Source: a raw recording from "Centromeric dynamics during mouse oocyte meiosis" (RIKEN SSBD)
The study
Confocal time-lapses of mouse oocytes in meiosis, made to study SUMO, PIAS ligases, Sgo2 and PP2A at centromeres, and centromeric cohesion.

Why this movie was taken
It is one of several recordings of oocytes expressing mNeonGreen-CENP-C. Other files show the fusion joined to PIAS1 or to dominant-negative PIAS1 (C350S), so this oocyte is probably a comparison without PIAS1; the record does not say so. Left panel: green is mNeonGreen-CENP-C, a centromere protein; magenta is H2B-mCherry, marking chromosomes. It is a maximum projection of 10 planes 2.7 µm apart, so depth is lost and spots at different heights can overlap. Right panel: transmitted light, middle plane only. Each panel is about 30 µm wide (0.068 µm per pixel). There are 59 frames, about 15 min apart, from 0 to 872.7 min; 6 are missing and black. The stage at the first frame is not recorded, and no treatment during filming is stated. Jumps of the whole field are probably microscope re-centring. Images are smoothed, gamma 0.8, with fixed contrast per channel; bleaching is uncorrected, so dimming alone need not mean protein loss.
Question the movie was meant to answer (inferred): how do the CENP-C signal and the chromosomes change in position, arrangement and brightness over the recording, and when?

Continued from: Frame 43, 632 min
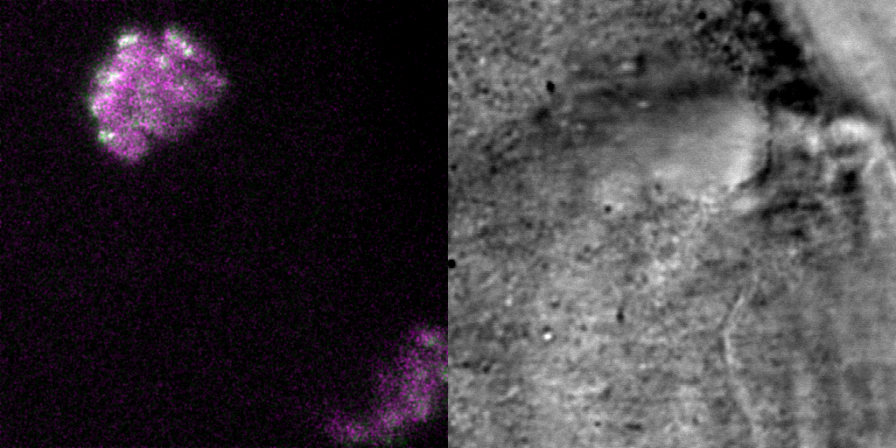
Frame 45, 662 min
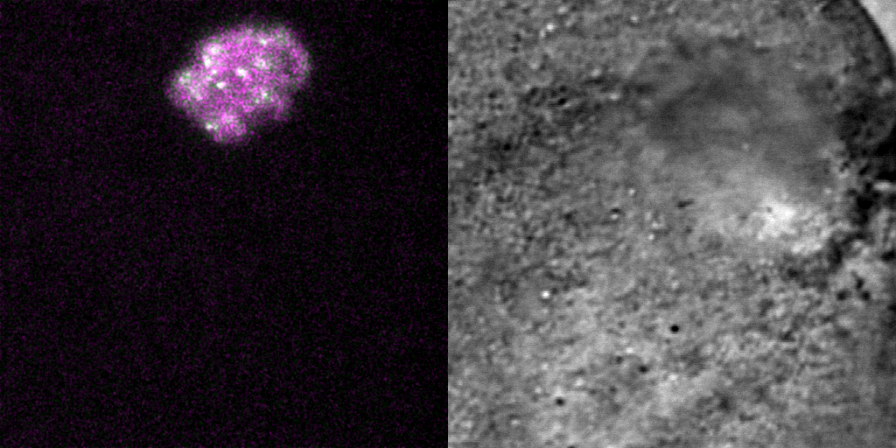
The oocyte has left anaphase I movement and is probably in telophase I or early transition to meiosis II, about 10.5-10.8 h after envelope breakdown. The better-seen group has nearly stopped packing: it stays roughly 9-10 by 8-9 µm, and H2B remains dense and lobed with no sign of dispersal or a nucleus re-forming. Mouse oocytes are known to enter meiosis II without an interphase, keeping chromosomes condensed (PMC4418673), and this fits. CENP-C on the arms has levelled off at about half the H2B signal, roughly four times its metaphase I value, so the fusion still coats general chromatin.

CENP-C foci lined the poleward border at 632 min, but by 647 min they were scattered over the group's face, and they remain so now. The group has probably turned toward an end-on view, or its kinetochores are losing their shared direction as the old spindle disassembles; projection cannot separate these.

The second group showed two trailing projections at 647 min and is now out of view, so further separation cannot be measured. The organelle-poor zone now surrounds the visible group near an indented surface. The membrane-like line is no longer evident, so abscission remains unproven.

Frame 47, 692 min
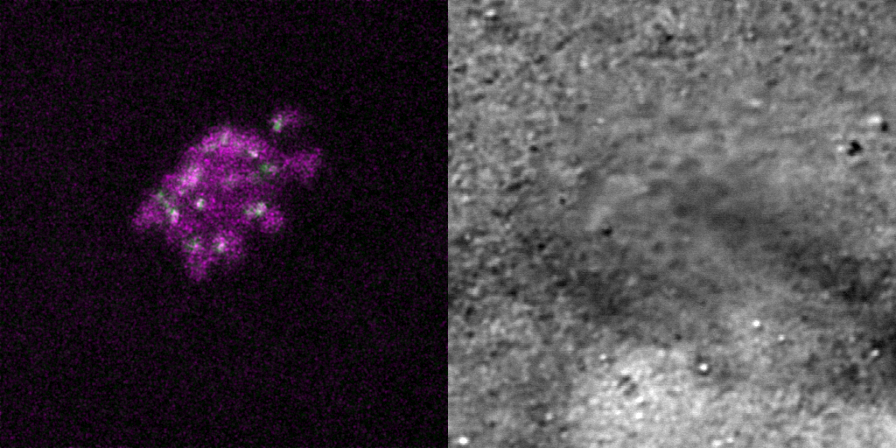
The oocyte is probably entering prometaphase II, about 11.0-11.3 h after envelope breakdown: its retained chromosomes are loosening from the compact telophase mass as a second spindle presumably assembles. The group has spread from about 9-10 by 8-9 µm to roughly 13 by 12 µm, stubby arms project from several sides, and one dyad sits apart. The arms stay condensed, with no nucleus re-forming, which strengthens the direct meiosis I-to-II reading.

CENP-C foci sit at the inner ends of most protruding arms and on the detached dyad's side facing the group. Kinetochores probably engage central microtubules while arms are pushed outward, much as in the first prometaphase belt. This favours real loss of the shared anaphase direction over turning alone. One close pair of foci, about 0.7 µm apart, may be sister centromeres still held together, though overlap is possible.

Both markers are dimmer, as expected when the mass opens, but CENP-C on the arms fell much more, from about 0.5 to 0.15 of the H2B signal within 30 min. Neither spreading nor depth explains that, and so fast a drop after hours of slow change is unlikely to be bleaching. The fusion has probably left general chromatin again while staying at centromeres, perhaps because Cdk1 activity is rising for meiosis II. The cortex and second group are out of view, leaving abscission untested.

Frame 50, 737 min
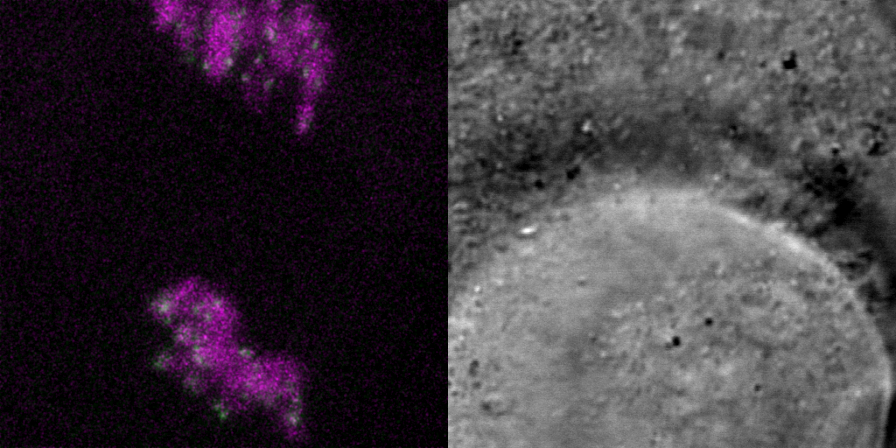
The oocyte has formed a clearly bounded first polar body and is assembling meiosis II in the chromosomes it kept, about 11.5-12 h after envelope breakdown. A curved membrane now separates a smooth, rounded compartment, about 30 µm across by its curvature, holding one chromosome set from granular cytoplasm holding the other. The line lost earlier was therefore probably out of focus. The border fades on one side, so a remaining midbody link cannot be excluded.

The two sets behave differently. By 707 min the retained dyads had spread into an array about 23 µm long, with most CENP-C foci inside and arms projecting outward, probably along a lengthening spindle. At 737 min this set is cut off, but its arms hang in parallel toward the polar body, suggesting a more ordered spindle. The polar body set stays compact, about 13 by 5 µm, with CENP-C foci around its edge and only slightly more on the side away from the oocyte, so it keeps at most a weak trace of its anaphase orientation.

Neither set has decondensed, and CENP-C on the arms is low in both. No metaphase II plate is evident, and sister separation cannot be judged.

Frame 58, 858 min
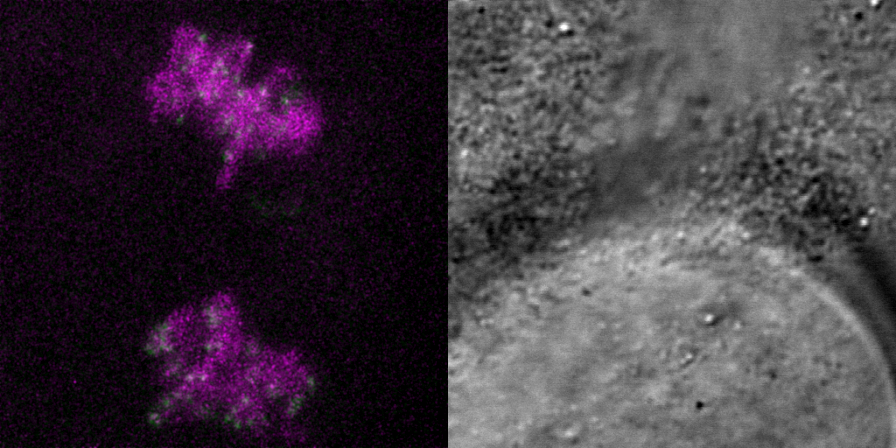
The oocyte has gathered its retained dyads into a rough metaphase II arrangement, about 13.6-14 h after envelope breakdown. The array about 23 µm long at 707 min was already a compact group when it came fully back into view at 797 min. It became an oblique band by 813 min, loosened at 843 min, and is now about 12 µm long and 5-7 µm thick. One arm still projects toward the polar body, so alignment is imperfect.

CENP-C foci lie mostly within the band, as expected if sister kinetochores attach to opposite poles and hold each dyad midway, but sister pairs are not resolved. A faint CENP-C-channel patch at 843 and 858 min, about 8 µm from the band's centre, may mark a spindle pole, though it lies off the band's perpendicular. Chromatids have not separated; unfertilised vertebrate oocytes are known to arrest here through Emi2 (PMC11811201).

The polar body set has become rounder, from about 13 by 5 to 11 by 7 µm since 737 min, without gaining area, probably by slow rearrangement or turning. Its chromatin stays condensed, and its CENP-C foci still lie around its edge, slightly more on the outer side, so it shows no comparable congression.

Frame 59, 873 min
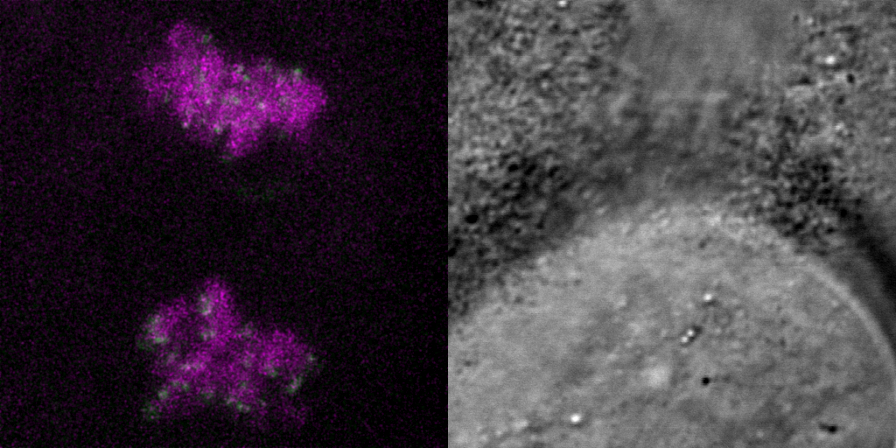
The oocyte is tightening its metaphase II plate about 14-14.3 h after envelope breakdown, and its sister chromatids have not visibly separated when the recording ends. The arm that hung toward the polar body at 858 min is no longer there as a long projection; only a blunt stub remains near that place, so the dyad probably drew in, although turning could hide it. The band is still about 12-13 µm long, with CENP-C foci mostly inside and a few at both borders. Sister pairs remain unresolved, so bi-orientation is inferred.

The faint CENP-C-channel patch persists about 7 µm from the band's centre and now lies closer to its perpendicular, modestly strengthening the pole reading. This suggests one pole faces the polar body.

The polar body set stays lobed and condensed, with CENP-C still mostly peripheral and no band forming. Metaphase II arrest is likely, but this short hold cannot prove it.

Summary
The oocyte segregates its chromosomes in two steps: homologs first, held by chiasmata until anaphase I, then sister chromatids, which remained together here. The nuclear envelope broke down between 15 and 30 min, and the chromatin condensed as the nucleolus shrank. From about 120 to 196 min the bivalents formed a ring with most centromeres facing inward, probably a prometaphase belt around an unlabelled spindle. Between 196 and 226 min CENP-C appeared at opposite ends of many bivalents, indicating bi-orientation, although the spindle probably also turned toward a side view. The bivalents then shuffled for about six hours while probable spindle poles moved from about 20 to 30 µm apart in projection, and a clear metaphase I plate stood only at about 587-602 min. Homologs separated between 602 and 617 min, with centromeres leading, and CENP-C briefly spread back over the arms. The chromosomes stayed condensed, the retained dyads spread from about 692 min, and a bounded polar body was clear by 737 min. By 858-873 min the oocyte held a rough metaphase II plate without visible sister separation. Microtubules, Cdk1, separase and cohesin were not imaged, so their roles come from other work.

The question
The movie answers this largely. Position and arrangement are clear: CENP-C went from about ten clustered foci (0 min) to many separate foci (60 min), inward-facing foci (120-196 min), opposite-end pairs (226-346 min), leading borders in anaphase (617-632 min), and foci mostly inside the metaphase II band (858-873 min). H2B shows condensation by 30 min, individual bivalents by 90-166 min, two sets at 617 min, and no decondensation between divisions. Absolute brightness is hard to read because of bleaching, depth and compaction, but CENP-C on the arms relative to H2B is informative: about 1.0 at 30 min, 0.2 at 346 min, 0.12 at 602 min, 0.37 at 617 min, 0.5 at 632-662 min, 0.15 at 692 min and 0.1 thereafter. Missing frames, cropping and rotation limit exact timing, and sister centromeres were not resolved. One oocyte cannot show any PIAS1 effect.

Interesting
1. CENP-C leaves the chromosome arms through prometaphase I, returns within 15 min at anaphase I in both chromosome sets, and leaves again on entry into meiosis II. A second CENP-C oocyte that divides does the same, while one that stays in metaphase I shows no return, so bleaching cannot explain the cycle. Low Cdk1 activity, which drives anaphase (PMC6168559), may let excess fusion bind ordinary nucleosomes. I am confident of the pattern and unsure of the cause. Add a Cdk1 inhibitor in metaphase I, prevent cyclin B1 loss, vary expression, use FRAP, and stain endogenous CENP-C.

2. Faint CENP-C-channel patches flank the chromosomes (75, 120 and from 256 min), vanish when the chromosomes look end-on, and reach about 30 µm apart before anaphase; one lies between the metaphase II band and the polar body (843-873 min). Other CENP-C oocytes show them too. They probably mark spindle poles, where mouse oocytes gather acentriolar microtubule-organizing centres (PMC4501430), carrying fusion or autofluorescence. I am fairly sure of the location and unsure of the cause. Co-image a pole marker and include uninjected oocytes.

3. After anaphase I, the polar body set keeps its CENP-C around its edge and never forms a band, while the retained dyads spread and congress (692-873 min). The polar body may lack an effective spindle. I am fairly sure of the difference, less so of its cause. Image tubulin and a Cdk1 activity reporter in both compartments across several oocytes.

